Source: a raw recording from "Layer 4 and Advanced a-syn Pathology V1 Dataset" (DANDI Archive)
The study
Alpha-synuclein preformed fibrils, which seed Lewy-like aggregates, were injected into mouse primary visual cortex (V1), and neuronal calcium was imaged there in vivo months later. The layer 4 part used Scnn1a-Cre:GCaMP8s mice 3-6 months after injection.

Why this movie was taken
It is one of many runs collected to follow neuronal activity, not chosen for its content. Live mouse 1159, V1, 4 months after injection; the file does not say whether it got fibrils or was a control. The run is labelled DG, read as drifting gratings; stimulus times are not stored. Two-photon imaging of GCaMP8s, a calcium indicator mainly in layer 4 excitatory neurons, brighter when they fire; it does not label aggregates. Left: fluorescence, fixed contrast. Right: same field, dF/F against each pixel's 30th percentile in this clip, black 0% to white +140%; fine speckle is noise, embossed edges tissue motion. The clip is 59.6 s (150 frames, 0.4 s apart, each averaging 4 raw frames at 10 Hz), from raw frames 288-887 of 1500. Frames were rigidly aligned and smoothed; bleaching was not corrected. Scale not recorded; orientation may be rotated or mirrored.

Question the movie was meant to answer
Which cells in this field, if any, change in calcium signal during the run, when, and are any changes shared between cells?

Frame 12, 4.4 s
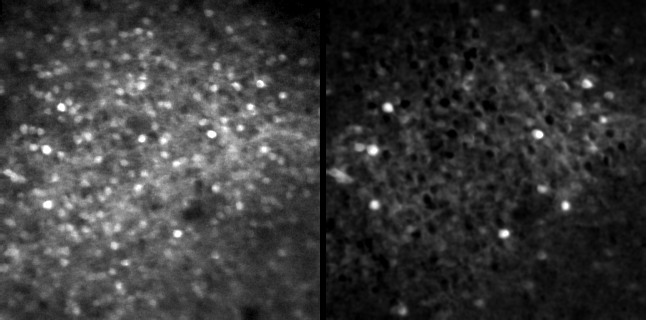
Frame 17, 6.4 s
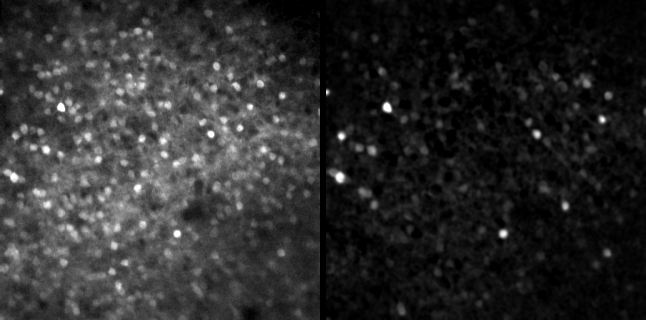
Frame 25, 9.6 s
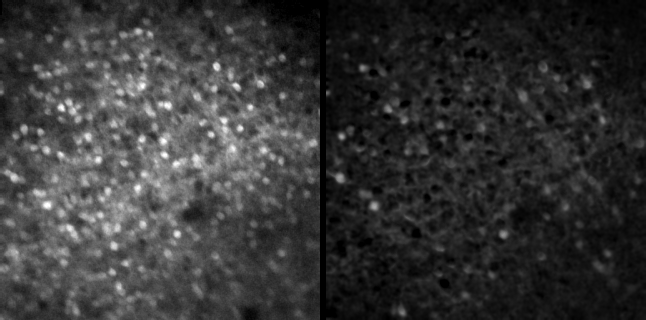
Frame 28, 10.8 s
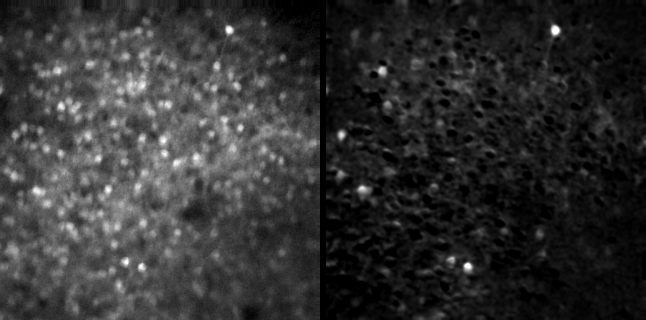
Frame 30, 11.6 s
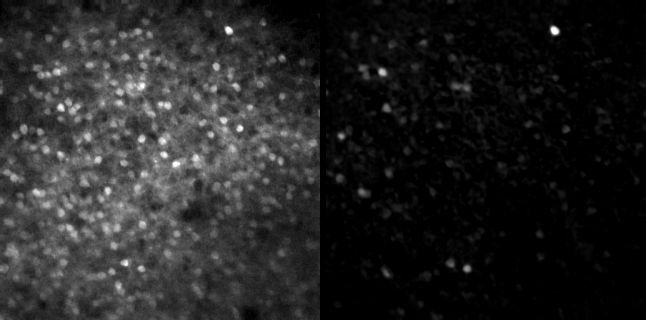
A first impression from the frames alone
The 4.4 s and 16.4-16.8 s onsets recruit largely the same neurons. Seen: at 4.4-4.8 s and again at 16.4-16.8 s the same five sites brighten together on both sides of the field, about 12 s apart. Other members of the 4.4 s group, including the neuron above the dark area and two flank cells, stay low the second time. The notes stress changing partners, so a repeated core with optional members is a new reading. Inference: the core could be a similarly tuned ensemble driven by a repeated grating, or an internally recurring assembly. The second onset is free of blur, so movement does not explain the overlap.

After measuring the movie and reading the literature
Same visual cortex neurons brighten together twice
In one minute of recording from one mouse's visual cortex, 6 to 9 scattered neurons out of about 300 measured brightened together twice about 12 seconds apart, where chance predicts about 2; the cause, perhaps a repeated picture or a change in the animal's alertness, could not be tested.

The cause of these events is untested: the files hold no stimulus times, no behaviour and no injection group, and no other opened movie shows this field.

What is seen: a scattered group of neurons in mouse V1 brightens at 4.4 s and again at 16.4-16.8 s. Of 307 regions, 13 rise at the first onset, 17 at the second and 9 at both, where about 2 are expected. Removing three suspect regions leaves 6 against 1.6; traces that tolerate movement give 6 against 1.5; both together give 5 against 1.3. It is the only 1 of 71 event pairs in the clip at p<0.01. After correction for those 71 pairs the full count is secure, the count of 6 marginal and the strictest count not significant.

Of the five named sites, all five rise cleanly at the second onset but only three at the first. The upper flank neuron was already bright, and one of the touching pair peaked about a second late. Of four neurons said to stay low the second time, only the one above the dark area clearly rose at the first; the others were mostly already on.

Movement was claimed absent at the second onset. That is not exact: away from active cells the image match falls slightly and stays lower (0.987 to 0.971), although shifts are under 0.15 px and the neuropil brightening itself may cause it. The pattern of a truly blurred frame does not resemble either onset.

Could processing have made this? Each frame averages 0.4 s, so exact synchrony cannot be judged. The cap hides the true size in bright cells. The baseline is fixed per pixel and cannot create a step at two times in selected cells. The clip is 600 of 1500 raw frames, so further repeats may lie outside it. These limits affect timing, size and count of repeats, not the identity of the cells.

A shared visual drive to similarly tuned cells is my best guess (about 45%), then a running or arousal change (30%), then an intrinsic assembly (15%). No 12 s rhythm exists, no third full recruitment follows, and outside the events only three sites move together consistently. Similar repeats also occur in this mouse's spontaneous run, in another field (5 of 174 pairs), so gratings are not needed for them.

V1 ensembles with a core and changing partners are already described in layer 2/3 (PMC8376248). This is one ordinary instance in a layer 4-targeted field, and says nothing about alpha-synuclein.

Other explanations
1. Running, arousal or another state change driving excitable cells (about 30%). For: field-wide neuropil rise and a lasting small fall in image match and sharpness at the second onset (the neuropil rise itself could lower both). Core activity fades after about 40 s. Against: other neuropil rises (frames 24, 114, 119, 128, 133) recruit 0-1 of the 13 first-onset members; random active sets of five co-fluctuate less than the core (0.02 against 0.28, p=0.011, frames 55-100). No behaviour record.

2. Intrinsic assembly (about 15%). For: residual co-fluctuation; repeats in the spontaneous run. Against: only two full recruitments; the five do not form one unit outside them: A follows E (0.67) but not B or C (-0.34, -0.16), and B does not follow E (-0.04).

3. Motion, focus or processing artefact (about 6%). For: the small image-match fall, and cells falling as well as rising. Against: motion-tolerant traces keep 6 shared; regional shifts at most about 0.2 px; the blurred-frame pattern correlates negatively with both onsets (-0.15, -0.21).

4. Chance after choosing the pair by eye (about 4%): excluded for the full count, not for the strictest one after correction for 71 pairs.

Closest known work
Nearest: PMC8376248 (opened, passages): mouse V1 layer 2/3 ensembles, spontaneous and evoked, keep core neurons while others rotate. Same: recurring core with changing partners. Differs: layer 2/3, many repeats over days to weeks, stimulus times known. Left as new: only that one such repeat is seen in a layer 4-targeted field, which is not a new principle.
PMC8643497 (opened, passages): fibril-seeded mice, S1 layer 2/3, higher pairwise correlation during whisking. Differs: area, layer, group comparison, no ensemble membership.
PMC7092962 (opened, passages): more V1 neurons respond to gratings toward layer 4. Differs: no co-membership analysis in the passages read.
PMC11015011 (not opened; abstract): stimulus-linked ensembles in mouse visual cortex.

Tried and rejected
- 12 s rhythm: lag-30 peak is this one pair, none at lag 60; no peak at 30 in population onset rate.
- Unmasked image match as proof of no movement: it falls from 0.984 (frame 41) to 0.951 (frame 44); my first draft wrongly said it did not dip. Repeated with active cells masked, local shifts and motion-tolerant traces.
- Left-panel traces: clipped, right panel used, itself capped at 140%.
- Core correlation over frames 48-110 (0.51): includes shared decay of the second event; frames 55-100 used.
- 'Four of five sites keep co-fluctuating' in my first draft: withdrawn; only B, C and D are mutually correlated above 0.4.
- Matching this field to the other runs of the mouse: no match.

